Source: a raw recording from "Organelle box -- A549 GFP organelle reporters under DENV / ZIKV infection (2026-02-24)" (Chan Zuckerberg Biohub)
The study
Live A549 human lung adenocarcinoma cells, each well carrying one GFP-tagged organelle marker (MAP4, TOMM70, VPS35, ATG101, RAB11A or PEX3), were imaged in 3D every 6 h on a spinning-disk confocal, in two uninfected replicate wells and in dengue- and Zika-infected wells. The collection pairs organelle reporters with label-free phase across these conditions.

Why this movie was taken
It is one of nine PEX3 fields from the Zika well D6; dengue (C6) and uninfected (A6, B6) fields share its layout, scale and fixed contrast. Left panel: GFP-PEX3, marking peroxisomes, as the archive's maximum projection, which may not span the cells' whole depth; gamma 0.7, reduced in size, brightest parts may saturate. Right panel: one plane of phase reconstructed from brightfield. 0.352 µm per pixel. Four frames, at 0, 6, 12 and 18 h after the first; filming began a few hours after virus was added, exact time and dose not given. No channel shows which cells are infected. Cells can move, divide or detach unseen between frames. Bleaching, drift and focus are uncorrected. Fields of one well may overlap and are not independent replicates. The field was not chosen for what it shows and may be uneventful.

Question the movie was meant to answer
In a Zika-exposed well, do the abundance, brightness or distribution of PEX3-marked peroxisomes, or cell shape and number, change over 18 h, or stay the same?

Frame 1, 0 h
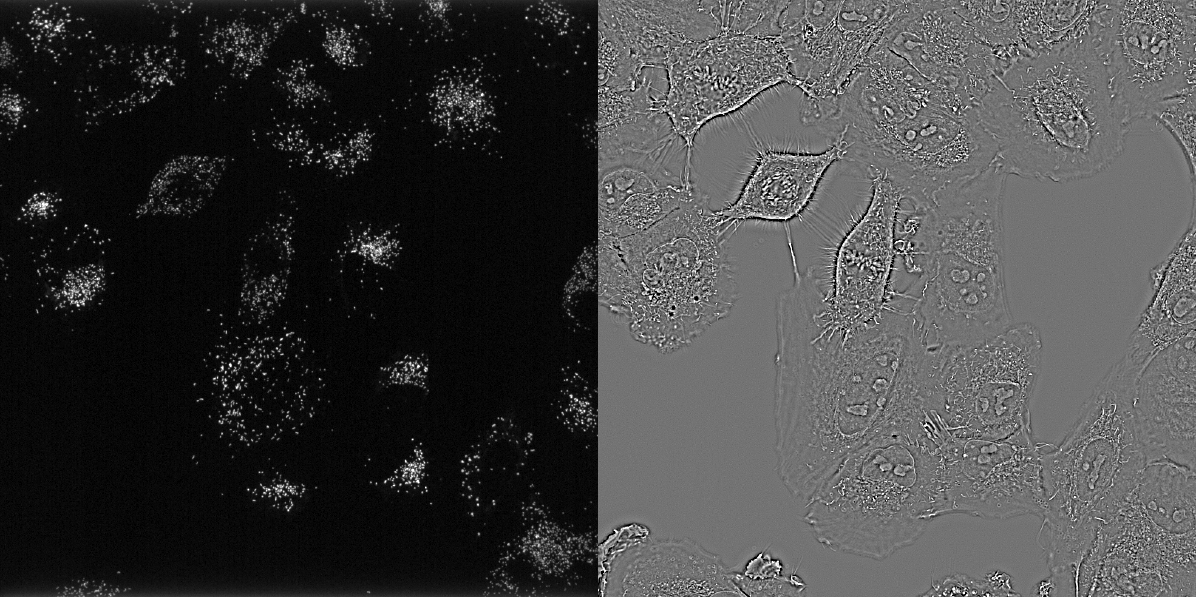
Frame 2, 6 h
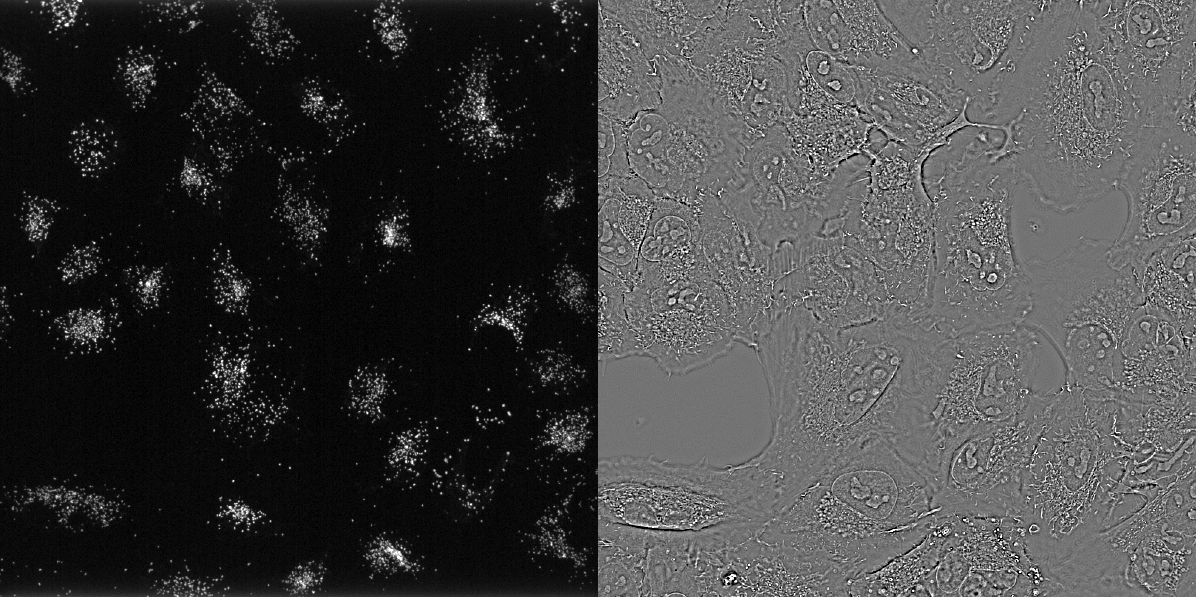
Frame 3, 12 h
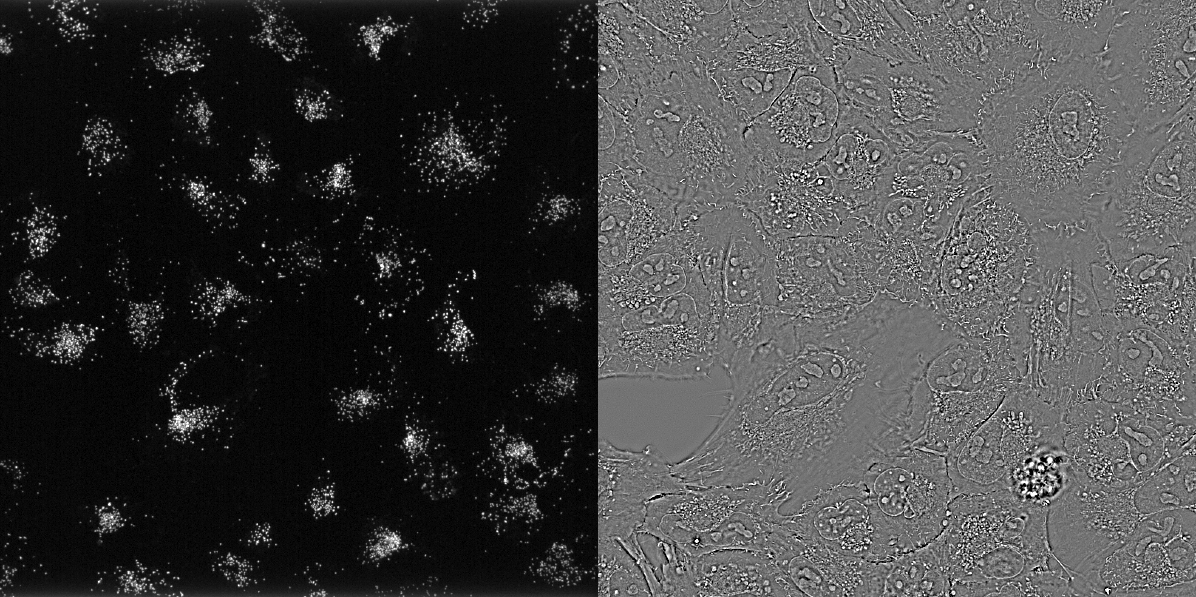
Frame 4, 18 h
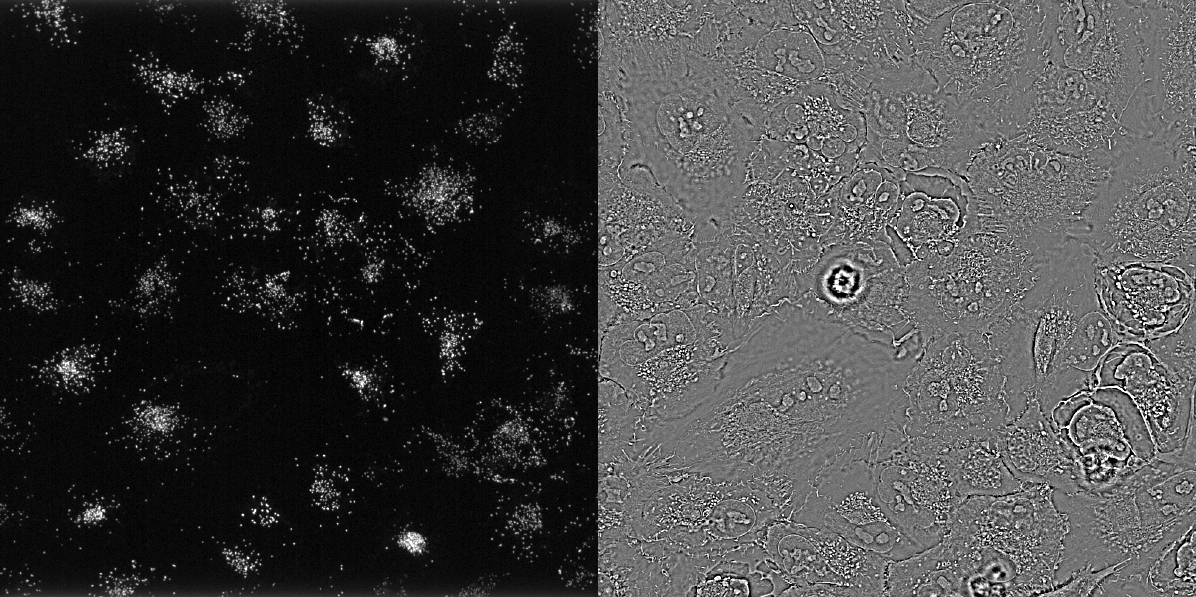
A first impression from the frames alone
Several cells acquire thick borders and smooth crescent compartments within one 6 h interval. Seen: no cell at 12 h shows this obvious morphology, while several do at 18 h, three of them close together. The notes report it in other fields of the Zika well and not obviously in uninfected fields. Established: Zika can cause large vacuoles in other cell types. Inference: local viral spread, vacuolization, cell-in-cell entry or crowding stress could each produce a late, clustered onset. Infection is unmarked and there is one Zika well, so cause is open.

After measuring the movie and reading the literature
Late Zika-exposed cells show thick-rimmed clear compartments
At the last time point, all three fields opened from one Zika-exposed well held a few lung cells with thick borders and smooth clear spaces around a compact centre, while one dengue and two uninfected fields showed none by eye; whether these spaces are vacuoles, and whether the cells are infected, is untested.

First, what could not be tested: no channel marks infection, no marker identifies the compartments, only one Zika well exists, scoring was not blind, and nothing was filmed between 12 and 18 h. The appearance is confirmed; its cause is not.

What is there. At 18 h the main Zika field holds four whole cells, plus two cut by the lower edge, with thick borders and smooth crescents or lobes around a compact centre containing nucleus, granular cytoplasm and peroxisomes. Three touch one another. At 12 h the same areas hold flat cells, though cells were not tracked.

Does it repeat? All three Zika fields opened show it at 18 h, with at least two cells in each of the other two. None of three control fields, one dengue and one from each uninfected well, shows it clearly. These controls were equally confluent, which argues against crowding alone. The Zika fields share one well and may overlap, so this is one exposed sample against three wells.

Measurements are mixed. High-contrast phase area ended higher in the two Zika fields measured than in the controls, but an uninfected field at 12 h nearly matched ZIKV_4 at 18 h on two other indices. Two automatic detectors failed to find plain crescents, one also hit the dengue field, and one gave no more signal at 18 h than at 0 h.

What it means. The best inferred reading, about even odds, is Zika-associated vacuolization. Zika vacuoles are published in myoblasts and neural progenitors and A549 cells round from about a day after Zika. Septated rounded pockets in one ZIKV_4 cell favour vacuoles or blebs. Against it, strands across some crescents resemble retraction fibres, and GFP in three of five pockets equals the level of medium, so gaps left by shrinking cells remain a serious rival. Cell-in-cell entry is less supported. Local spread is untested.

Could the data handling make it? Phase is a single plane, neither projected nor averaged; cutting through a tall cell and reconstruction ringing can thicken rims. Sharp, normal neighbours argue against this making the whole form. GFP is a projection, so signal over a crescent may lie above or below it.

Peroxisomes. Among four crescent cells, two are low and two above the field median; three have wide spread. Peroxisome loss reported in astrocytes is neither reproduced nor refuted.

Novelty. There is no source paper. The nearest opened is PMC7508361; what remains is A549, the live label-free view and the peripheral form. Monel et al. could not be opened, so A549 coverage there is unchecked.

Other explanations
1) Retraction gaps: a rounding cell leaves a medium-filled crescent beside its neighbours. FOR: thin strands across some crescents resemble retraction fibres; GFP at medium level in 3 of 5 pockets. AGAINST: septated rounded pockets in one ZIKV_4 cell. About 25%; could itself be cytopathic.
2) Cell-in-cell entry or overlap. FOR: compact inner mass in a crescent space. AGAINST: no host nucleus identified in most; the septated cell has one central nucleus. About 10%.
3) Large clear blebs, oncosis, crowding, well or edge effect, not viral. FOR: one Zika well; debris and dead cells in every condition. AGAINST: equally confluent uninfected fields lack the form. About 10%.
4) Focus, single-plane or reconstruction effect. Phase is one plane, so a tall cell cut above its neighbours could gain a thick rim, and high-pass reconstruction exaggerates rims. It is not a projection or averaging product. AGAINST: neighbours in the same plane are sharp and ordinary, and pockets are closed and cell-specific. About 3% for the whole form; rim thickness could be partly this.
5) Mitotic rounding: no crescents in rounded control cells, and nucleoli persist here. Under 2%.

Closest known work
Nearest opened: PMC7508361, Zika in human myoblasts, strong caspase-independent vacuolization at 48 h by electron microscopy. Same: vacuoles late after Zika. Differs: cell type, time, method, infection verified. Left as new: A549, live label-free view, peripheral crescent form; its cause is untested.
PMC9431523 (opened): A549 with Zika, impedance falls and cells round from about 24 h; same cell line, compatible time; the returned passages do not mention vacuoles.
PMC9555206 (opened): Zika in neural progenitors, 217 of 247 infected cells vacuole-positive. Differs: cell type, electron microscopy.
PMC6971992 (opened): review naming ER-derived vacuolization as a Zika feature.
PMC6678468 (opened): Zika lowers PEX3 and peroxisomes in fetal astrocytes by 24-48 h; no consistent loss in the four cells here.
PMC5850360 (opened): Zika strain cytopathic effects in other lines; A549 mentioned only as permissive.
Monel et al. 2017, PMC5470047: could not be opened; known here through citing papers as ER-derived vacuoles and paraptosis-like death in HeLa, fibroblasts and astrocytes.
PMC9267113 (abstract only): drug-treated A549 fill with macropinosome-derived vacuoles, so an ER origin cannot be assumed.

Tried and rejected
Pocket detector: failed its positive control and also hit the dengue field once; discarded. Ridge detector: caught debris and rounded cells, missed most crescents, no excess at 18 h over 0 h in the main field; discarded. First hand polygons crossed rims; redrawn in a check, one still touches a rim. Phase SD and GFP as tests of medium v cell content: inconclusive. PEX3 amount: no consistent change. Frame duplication rejected. Clustering statistics not attempted: too few cells.

